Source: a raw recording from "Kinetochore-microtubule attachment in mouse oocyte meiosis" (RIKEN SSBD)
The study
The authors ask how the stability of kinetochore-microtubule attachments is regulated in space and time during meiosis I in mouse oocytes, and what Aurora B/C kinase, bivalent stretching and kinetochore phosphorylation contribute.

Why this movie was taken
It is one of several recordings filed under Figure 7B, a set made to follow kinetochores and chromosomes in live oocytes with the Aurora B/C inhibitor AZD1152. The archive says the drug was added 3 h after nuclear envelope breakdown, but the frame of addition is not recorded, this part may not include it, and the set may contain untreated controls. This is one of two recordings in the session, probably consecutive parts. Left panel: confocal fluorescence, a maximum projection of 17 planes 1.5 µm apart, so depth is lost; green is mEGFP-CENP-C (kinetochores), magenta is H2B-mCherry (chromosomes). Right panel: transmitted light, middle plane only. 43 frames about 5.07 min apart, 0 to 212.8 min; 0.119 µm per pixel, 30 µm field. The stage at the first frame is not recorded. Six frames are missing and black. Whole-field jumps are probably microscope re-centring. Images are smoothed, at fixed contrast, uncorrected for bleaching. Microtubules are not labelled.

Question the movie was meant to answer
How do the arrangement, shape and position of the chromosomes and their kinetochores change over time in this oocyte, and is any change attributable to Aurora B/C inhibition?

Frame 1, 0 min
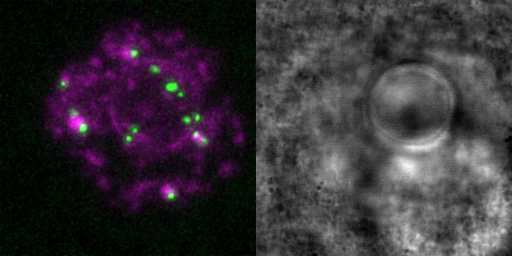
The oocyte is still in, or only just leaving, prophase I arrest, with its chromatin housed in the large nucleus called the germinal vesicle. H2B shows loosely packed chromatin spread through a rounded territory about 20 µm across, with no separate bivalents. Transmitted light shows an intact nucleolus about 10 µm wide, and thin H2B arcs follow part of its rim. The nuclear envelope is not labelled, but this confinement suggests it has not broken down.

A mouse oocyte carries 20 bivalents, each a pair of homologues held together by crossovers and cohesin, with 40 sister-kinetochore pairs in all. CENP-C marks only about a dozen or so foci here, so centromeres are probably clustered, with some overlap in projection. Several foci sit against bright H2B patches, probably chromocentres of pericentromeric heterochromatin; others border the nucleolus.

After breakdown, chromosomes normally condense, a spindle assembles around them, and homologous kinetochores attach to opposite poles, stretching the bivalents. In other work, Aurora B/C phosphorylates kinetochore proteins and destabilises wrong attachments; AZD1152 tests that control. If the archived schedule applies, the drug comes 3 h after breakdown, so this nucleus is a pre-drug baseline. Spindle attachments have presumably not yet formed, although microtubules are unseen.

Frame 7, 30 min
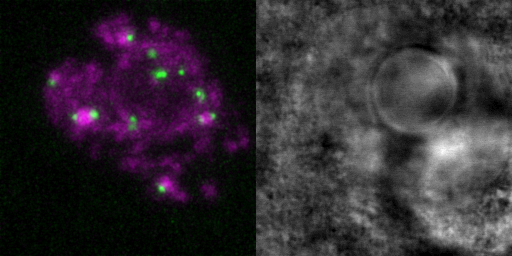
The nucleus is probably approaching envelope breakdown, with its chromatin losing its rounded outline while the nucleolus persists. The H2B territory is still fairly rounded at 25 min, but by 30 min a deep notch separates two chromatin lobes near the nuclear edge and patches on the opposite side stand further apart. In other mouse oocytes, microtubules and their organising centres indent the envelope shortly before it breaks down, which could produce such a notch. Early condensation pulling chromatin away from the envelope is an alternative, and neither envelope nor microtubules are labelled.

The nucleolus remains about 10 µm wide and sharply bounded, and free CENP-C stays slightly more concentrated among the chromatin than in the cytoplasm. Nucleoli normally disperse and nuclear proteins leak out around breakdown, so both argue that the envelope is still closed. The H2B arcs along the nucleolar rim have become indistinct, consistent with chromatin reorganising.

CENP-C foci largely keep their neighbours. The two flanking one bright chromocentre were there at the start and remain about 2 µm apart, though their axis has turned. Centromeres therefore still seem held within this chromatin framework, with no sign of spindle-driven sorting.

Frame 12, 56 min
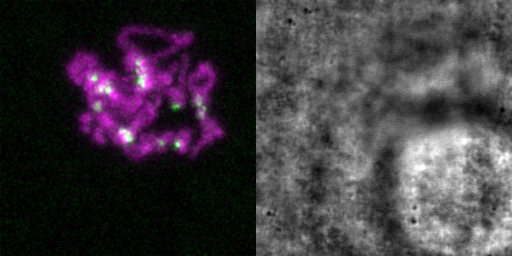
The oocyte has probably broken down its nuclear envelope and entered prometaphase I, most likely between 41 and 51 min. The nucleolus is still visible at 41 min but gone by 51 min. Free CENP-C, more concentrated among the chromatin than in the cytoplasm until 41 min, has lost that excess by 51 min, as expected once the envelope opens. Over the same gap the diffuse H2B haze resolves into distinct threads. CDK1 activation normally drives both envelope disassembly and condensin-dependent compaction.

Chromatin gathers mainly before this. Its projected territory shrinks by about a quarter between 30 and 41 min and becomes narrower, while one thread about 6 µm long projects from it. Condensation drawing chromatin off the envelope is a likely cause, though rotation of the nucleus or cytoskeletal forces could contribute. By 56 min the chromosomes are thicker, in an open tangle of roughly 18 by 16 µm that is only slightly more compact.

CENP-C clusters begin to split as well: one becomes a short row by 41 min, and around twenty foci are discernible at 51 min, suggesting centromeres loosening from shared chromocentres. There is no belt or two-pole kinetochore sorting yet. With breakdown near 41–51 min, adding drug 3 h later would fall after this recording ends, so these changes are probably drug-free.

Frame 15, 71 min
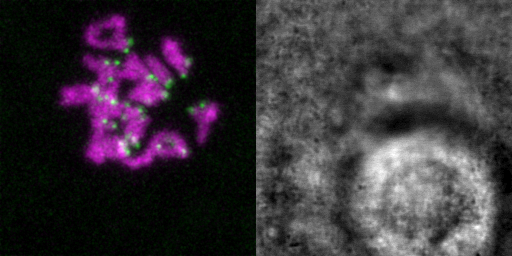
The oocyte is in early prometaphase I, about 20–30 min after probable envelope breakdown, and its tangled threads are compacting into recognisable bivalents. One looped chromosome shrinks from about 9 to 5 µm across while its arms thicken, a true shape change that suggests condensin-driven shortening. The thicker bodies separate, including one at the periphery. The whole set still spans about 18 µm, so the gathering seen earlier has hardly continued.

CENP-C clusters resolve most between 56 and 66 min, from twenty-odd to thirty-odd foci, close to the 40 sister-kinetochore pairs expected, and the number then holds to 71 min. Centromeres are probably being freed from shared heterochromatin, perhaps helped by early microtubule forces. Several foci now sit at chromosome edges; the peripheral chromosome's two face the main group, as they might if pulled toward a central microtubule mass. Two foci at one corner of the ring lie only about 1 µm apart; if they are homologous kinetochores, that bivalent is not yet stretched. No belt or bipolar sorting is evident.

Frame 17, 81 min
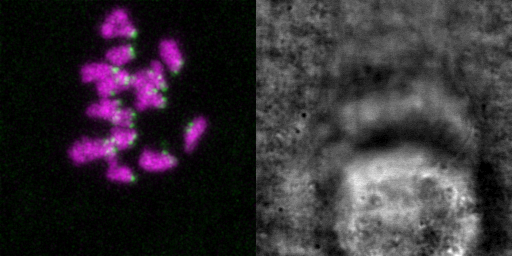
The oocyte is progressing through early prometaphase I, with its bivalents individualising and turning their kinetochores toward a shared region. H2B-marked bodies shorten into stout rods: the looped bivalent's hole closes by 81 min, the forked peripheral one becomes a rod, and the curved link joining two neighbours at the base disappears. Condensin-driven compaction probably accounts for the shortening.

CENP-C foci increasingly lie along one side of the main column, with arms pointing away, while the isolated bivalent across the gap keeps its foci facing back. Microtubules gathering between them could pull kinetochores inward while chromokinesins push arms outward, an early step toward the ring-like prometaphase belt described in other mouse oocytes. The column now extends about 20 µm, but a complete belt is not clear in this projection.

Several bivalents show foci close together on the same side, about 1 µm apart, so they do not look stretched between opposite poles. Stable biorientation therefore seems unlikely yet, and this reorganisation still probably precedes the drug.

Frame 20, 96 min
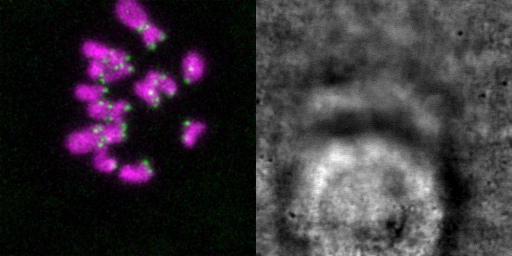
The bivalents are probably taking up positions around a central microtubule mass, the early stage of a prometaphase belt. The chromosome column bows outward, and the inner cluster that touched it at 81 min is mostly separate by 96 min, so the set now forms an incomplete ring at least 21 by 16 µm around a wider chromatin-poor space. The uppermost bivalents also swing, turning their CENP-C foci toward that interior.

This inward-facing pattern now recurs around most of the ring, which strengthens the earlier idea that microtubules draw kinetochores inward while chromokinesins push arms outward. With microtubules unlabelled and depth projected, a shell of chromosomes seen end-on cannot be excluded. The inner cluster may simply lie above or below the rest.

Individual bivalents appear shorter, but tilting could explain much of this. Where paired foci can be followed, they are about 1.2–1.8 µm apart, so bivalent stretching and stable biorientation are still not evident. Nothing here requires drug action.

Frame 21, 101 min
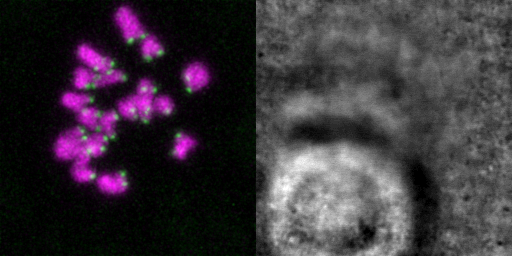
The bivalents keep spreading around the central space while their kinetochores stay turned inward, so the prometaphase belt is probably still being built. The set widens from about 16 to 18 µm, mainly because the rounded bivalent on the far side moves about 2 µm away from the main column. The upper and lower ends of the column also slide slightly in opposite directions, suggesting that the assembly is tilting or shearing. Chromokinesin-driven arm pushing or growth of a microtubule mass could produce this, though both are unseen.

The inner cluster resolves into about four lobes, each with CENP-C foci. These are probably individual bivalents separating or turning in depth, rather than one chromosome coming apart.

The uppermost pair and the lowest bivalent clearly point their CENP-C foci inward. Separations in readily paired foci remain about 1–2 µm; the widest, on the lower far-side bivalent, lies along its inward face. Sustained bipolar stretching is therefore still not evident, and nothing here calls for Aurora inhibition.

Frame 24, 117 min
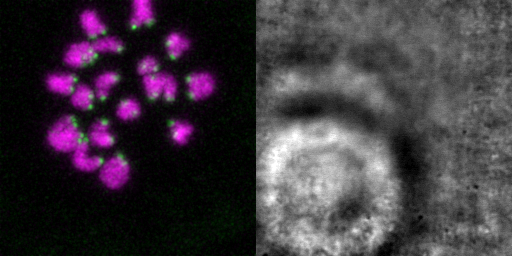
The bivalents continue to individualise and spread around the central space, about 65–75 min after probable breakdown, so prometaphase belt formation probably continues. One lobe of the inner cluster leaves by 106 min, briefly lies against a bivalent on the main-column side, and stands alone by 117 min, which supports reading those lobes as separate bivalents. The uppermost pair also parts, and the set widens from about 18 to 20 µm. About 16–20 bodies can now be distinguished, approaching the expected 20.

Several bivalents hold two CENP-C foci at the corners of their inward face. The uppermost pair opens from about 1.5 to 2.2 µm, while another widens to about 2.4 µm at 111 min and then narrows again. Microtubules may be tugging homologous kinetochores apart intermittently, although rotation in projection could do the same. One curved bivalent keeps foci near opposite ends, about 2.3–2.9 µm apart, and could be under early tension. The pairs share no common axis, so collective biorientation is still not evident, and none of this requires the drug.

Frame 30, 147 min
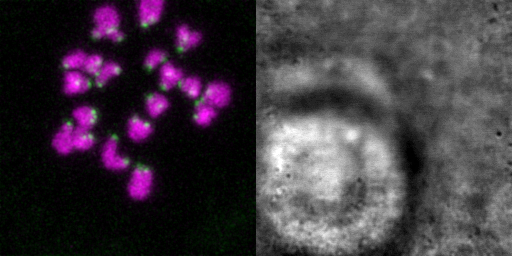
The bivalents are repositioning individually within the prometaphase assembly, probably as microtubules bipolarise or as chromosomes slide around the microtubule mass. The small far-side bivalent steadily approaches its large neighbour, closing from about 6 to 3 µm. The main column splits into upper and lower groups, mostly after 137 min, while the remaining inner-cluster lobes part and help form a loose row across the interior. Because neighbours move differently, whole-field drift cannot explain this, though tilting of a ring could contribute.

Peripheral kinetochores still mostly face inward. Three curved bivalents now hold CENP-C foci near opposite ends for much of the interval, roughly 2.6–3.7 µm apart, strengthening the case for tension on a subset. The triangular inner bivalent instead narrows from about 2 to 1.3 µm, by relaxation or rotation. Their axes still differ, so stretching is individual rather than collective biorientation. By the archived schedule, this remains drug-free remodelling about 95–105 min after breakdown.

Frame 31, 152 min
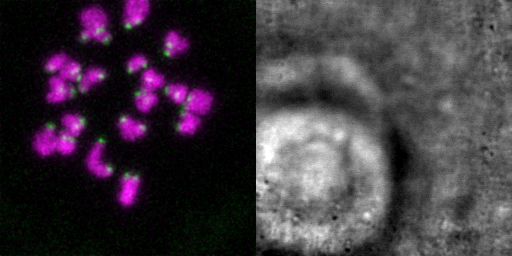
The bivalents in the interior are being pulled or rotated individually while the peripheral ones largely hold their places, so microtubules are probably still acting chromosome by chromosome. Most of the set shifts together, as does the transmitted-light background, so only motion relative to neighbours counts. One interior bivalent closes on the one above it from about 4.2 to 2.5 µm and now touches it.

The triangular bivalent broadens into a shallow, notched V with its CENP-C foci at the two tips, which separate from about 1.5 to 2.4 µm. This reverses its earlier narrowing. Opposing kinetochore pulls, gained and lost as attachments turn over, could do this, but rotation in projection remains possible.

The curved bivalent goes from about 3.3 to 3.6 µm and the elongated one on the opposite flank stays near 2.6–2.8 µm, consistent with persistent tension. Their axes still differ, and paired foci on the lowest bivalent remain only about 1 µm apart, so collective biorientation has not been reached.

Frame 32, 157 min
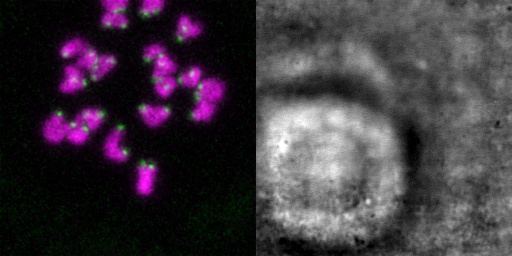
Kinetochore forces on the bivalents still look individual about 105–115 min after probable breakdown, with some bivalents gaining apparent stretch while another loses it. The triangular bivalent keeps opening: its CENP-C foci, at the tips, separate from about 2.4 to 2.8 µm, continuing the previous interval's change and favouring opposing microtubule pulls. The elongated bivalent on the opposite flank widens slightly, from about 2.5 to 2.9 µm, while the curved one narrows from about 3.5 to 2.9 µm. Attachment turnover could produce such mixed changes, though rotation in projection could too.

After allowing for a field shift of about 2 µm, most bivalents hold position. The smallest interior bivalent closes on its neighbour from about 2.6 to 1.8 µm, making a chain of three, and the elongated one comes into contact with the adjacent bivalent, probably through local sliding.

The lowest bivalent's paired foci remain about 1 µm apart, and axes still differ, so there is no shared biorientation. The archived schedule makes this pre-drug.

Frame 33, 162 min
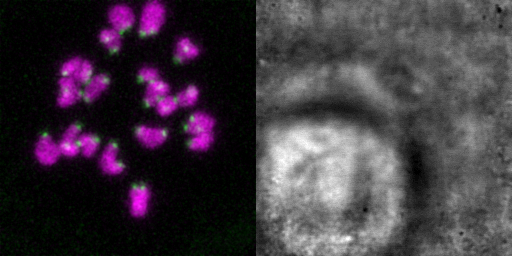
The bivalents are still rearranging locally about 110–120 min after probable breakdown, with kinetochore forces probably acting on each one separately. The triangular bivalent keeps broadening: its tip-positioned CENP-C foci move from about 2.85 to 3.05 µm apart. That last step is small, but it extends a rise from 1.4 µm over several frames, so opposing pulls now look likelier than a brief rotation. The elongated bivalent holds near 3.1 µm, while the curved one narrows again, from about 3.0 to 2.4 µm, through lost tension or tilting out of plane.

Beyond a shared field shift of about 2.5 µm, the small interior bivalent joins its neighbours to make a chain of four. The two large bivalents on that flank slide roughly 1–1.5 µm relative to the triangular one, probably by lateral transport along microtubules.

Paired foci on the lowest bivalent stay about 1 µm apart, facing inward. With no common axis, collective biorientation is still not evident, and the archived schedule still makes this pre-drug.

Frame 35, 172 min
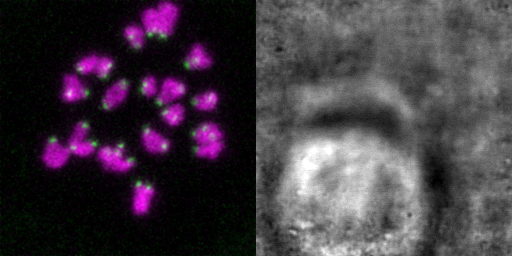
The bivalents are separating and re-pairing locally, about 120–130 min after probable breakdown, so microtubule-driven sliding probably continues. The interior chain of four comes apart: the small bivalent retreats from its neighbour from about 2.7 to 4 µm, so that contact was transient. Elsewhere one bivalent leaves its group to lie against the curved bivalent, and the uppermost two converge.

The elongated bivalent is now a free rod with CENP-C foci at its tips, about 3.2 rising to 3.5 µm apart. Its shape and the duration of this separation favour opposing kinetochore pulls. A chain member also seems to widen, from about 2.5 to 3 µm, although its foci are harder to pair. The triangular bivalent stops widening, at about 2.6–3 µm, and swings roughly 30° to lie nearly crosswise to the rod.

The lowest bivalent's foci remain only 1–1.3 µm apart. Tension may thus be spreading bivalent by bivalent without a shared spindle axis, still before the scheduled drug addition.

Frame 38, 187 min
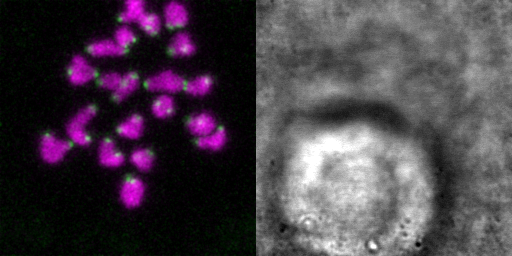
Opposing microtubule pulls are probably stretching some bivalents more strongly, about 135–145 min after probable breakdown, while others lose their stretch. One former chain member's CENP-C foci separate from about 3.0 to 4.8 µm while its chromatin elongates between them. A bivalent on the upper flank follows, to about 4.3 µm. Elongation over successive frames makes real tension likelier, although tilting into the image plane could add to it. Both now lie roughly parallel, the first hint of a shared axis.

The gain is uneven. Beside the large outer bivalent, a second bivalent curves as its foci part from about 2.5 to 3.9 µm, then holds near 3.7 µm on a steeper axis, and the free rod stays oblique near 3.5 µm. The curved bivalent followed earlier instead parts from its visitor as a compact V only about 2 µm wide. The triangular one falls from about 2.7 to 1.2 µm at 182 min, then reopens as a wedge to about 2.7 µm. Attachments lost and remade, or rotation toward the viewer, could do this.

The smallest former chain member reaches the rod and overlaps its opposite side, probably passing above or below it. The lowest bivalent's closely spaced foci still face inward, so biorientation is incomplete. By the archived schedule, this increasing tension arises without Aurora inhibition.

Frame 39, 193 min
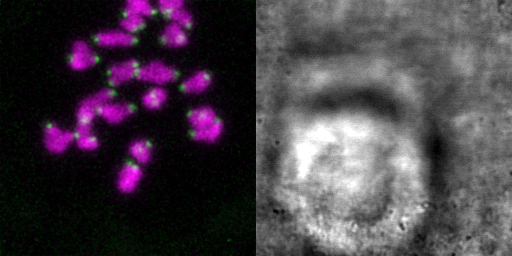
Opposing microtubule pulls are probably spreading to more bivalents and lining them up, about 140–150 min after probable breakdown. An interior wedge-shaped bivalent lengthens into a rod as its CENP-C foci, now near its ends, part from about 2.4 to 3.8 µm. This chromatin elongation favours tension, although tilting could contribute. The two longest bivalents hold or gain slightly, at about 4.6–4.8 µm, so their stretch is sustained.

Several stretched bivalents now lie roughly parallel, and the overlapping oblique rod and small bivalent turn toward the same direction. That strengthens the earlier hint of a shared axis, as a bipolarising spindle would impose.

Beyond the field shift, the wedge-shaped bivalent and a V-shaped neighbour slide about 1.5–2.5 µm to meet the curved one, so overlap obscures its stretch. The lowest bivalent's foci stay about 1 µm apart, facing inward, and no compact plate has formed. Biorientation is thus partial and, by the archived schedule, still pre-drug.

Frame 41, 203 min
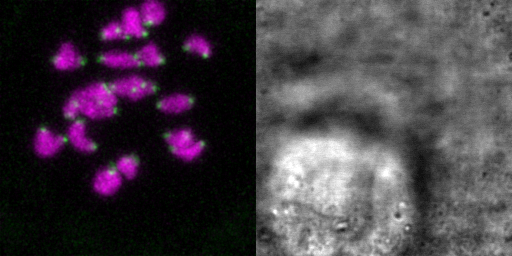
Opposing microtubule pulls are probably recruiting more bivalents and turning them onto a common axis, about 150–160 min after probable breakdown. The isolated oblique bivalent swings roughly 20° to lie nearly parallel with the longest rods, while its tip-positioned CENP-C foci part from about 3.2 to 3.8 µm. The V-shaped bivalent leaves the curved one and opens into a crescent, its foci separating from about 2 to 3.6 µm. The two longest rods still hold near 4.2–4.9 µm, as sustained biorientation would require.

Local sliding continues beneath this order. After the field shift, the small interior bivalent appears to cross about 2.5–3 µm to overlap a long rod, which would explain the two extra foci over that rod's middle. The curved bivalent and its neighbours merge into one mass in projection, hiding their stretch.

The lowest bivalent's foci remain about 1 µm apart, facing inward, and the set still spans over 20 µm without a plate. Biorientation is spreading but incomplete, still before scheduled drug addition.

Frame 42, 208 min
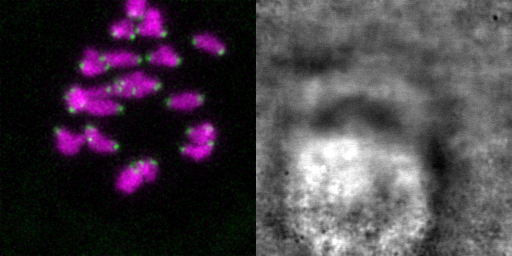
Opposing microtubule pulls are probably stretching still more bivalents along the shared axis, about 155-165 min after probable breakdown. The crescent straightens and swings roughly 20-25° toward that axis, its CENP-C foci moving from about 3.5 to 3.8 µm apart. The outlying upper bivalent lengthens, its foci parting from about 2.5 to 3.4 µm. The crescent's neighbour tapers toward it, and that bivalent's leading focus seems now to overlap the crescent, giving an apparent gain from about 2.6 to 4 µm. Tension fits these shapes, though tilting could contribute.

The merged mass now resolves into rod-like bodies fanning out from a bright overlap, showing that stretched bivalents were hidden there. Sliding along microtubules probably continues: a long rod leaves one neighbour for another while keeping its length of about 4.3 µm.

The lowest bivalent's close foci still face inward, now against its small neighbour, and no compact plate has formed. Biorientation remains incomplete and, by the archived schedule, drug-free.

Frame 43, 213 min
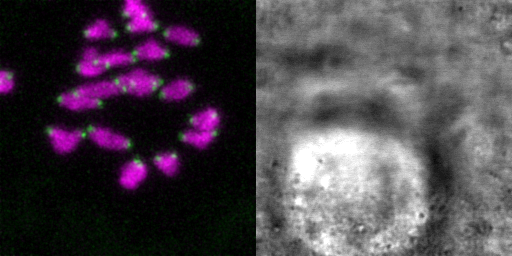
Opposing microtubule pulls probably now stretch most visible bivalents, about 160–170 min after probable breakdown. The former crescent straightens fully as its CENP-C foci part from about 3.9 to 5 µm. Its neighbour's leading focus is now clear of it, confirming that bivalent's stretch of about 4 µm. The small upper bivalent widens from about 2.1 to 3.5 µm, and the lower far-side one slightly, from about 3.4 to 3.7 µm.

Positions remain unsettled. The outlying upper bivalent approaches the group, and the lowest bivalent's small neighbour parts from it, leaving the lowest with closely spaced, inward-facing foci. One body with CENP-C appears about 5 µm beyond the others, roughly along the shared axis and partly outside the field. At the same time the fanned mass loses its bright overlap, roughly 30% of its H2B signal and two CENP-C foci, while the field hardly shifts. The body is therefore probably a bivalent from that mass, carried about 8 µm in 5 min, perhaps poleward through unbalanced attachment. Entry from outside the field is less likely but possible.

The recording thus ends with widespread stretch but no plate. By the archived schedule, this is still pre-drug, so no change here can be attributed to Aurora B/C inhibition.

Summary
In meiosis I, microtubules must capture homologous kinetochores from opposite poles, placing each bivalent under tension. This oocyte began with chromatin spread through its germinal vesicle, centromeres clustered and nucleolus intact. The chromatin drew together between 30 and 41 min. Between 41 and 51 min the nucleolus disappeared, free CENP-C lost its nuclear excess and H2B threads emerged, so the envelope probably broke down then. By 66–71 min, chromosomes were shortening, probably through condensin, and CENP-C clusters had resolved into thirty-odd foci. From 81 to 117 min, bivalents spread into an incomplete ring with kinetochores facing inward, consistent with a prometaphase belt around unseen microtubules. Between 117 and 182 min, bivalents slid and re-paired individually; a few held kinetochores about 2.5–3.7 µm apart, while others, such as the curved and triangular bivalents, gained separation and lost it again. From 187 min, several elongated to 4–5 µm and became roughly parallel, suggesting a bipolarising spindle; in other mouse oocytes, spindle elongation stretches homologous pairs toward opposite poles (PMC12457643). By 213 min most visible bivalents looked stretched, but no plate, anaphase or complete biorientation appeared.

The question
This movie partly answers the question. It shows clearly how arrangement and shape change: confined chromatin (0 min), compact bivalents with inward-facing kinetochores (81 min), individually rearranging bivalents (152 min), then stretching on a shared axis (187 and 213 min). It does not answer the drug part. With breakdown near 41–51 min, the archived schedule puts AZD1152 at about 221–231 min, after the last frame; the second recording may contain it. Spreading stretch is thus probably a drug-free baseline. No abrupt change marks an addition, but an unrecorded schedule deviation or control status cannot be excluded, and there is no attachment or phosphorylation marker. Another oocyte in the set, which lost its nucleolus at 30–35 min, gathers its bivalents into a band about 10 µm wide by 198–213 min. This oocyte is still about 20 µm wide then, so baseline pace varies between oocytes and slow alignment alone cannot be read as a drug effect.

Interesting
1. The lowest bivalent keeps its kinetochores about 1 µm apart and facing inward from about 96 min to the end, while others stretch. It may be laterally attached or have both homologues linked to one pole. The close spacing is fairly certain, the cause is not. Labelled microtubules and cold-stable fibre imaging would test it.

2. At 213 min one body, probably a bivalent, appears about 5 µm beyond the group as the fanned mass loses a bright overlap and two CENP-C foci. It probably moved about 8 µm in 5 min, perhaps poleward through unbalanced attachment, though entry from outside the field is possible. Confidence is moderate from one frame; faster, wider imaging with labelled spindle poles would distinguish these.

3. A round, refractile body about 15–17 µm wide lies beside the nucleus from the first frame and then beside the chromosomes, overlapping the lowest ones in projection. Similar bodies appear in three other oocytes of the set, so it is more likely an oil droplet left by injecting the reporter mRNA than a natural organelle. It could still obstruct chromosome movement or the spindle. Its presence is clear, but its identity and effect are guesses. A lipid or oil dye, and comparison with uninjected oocytes, would test this.

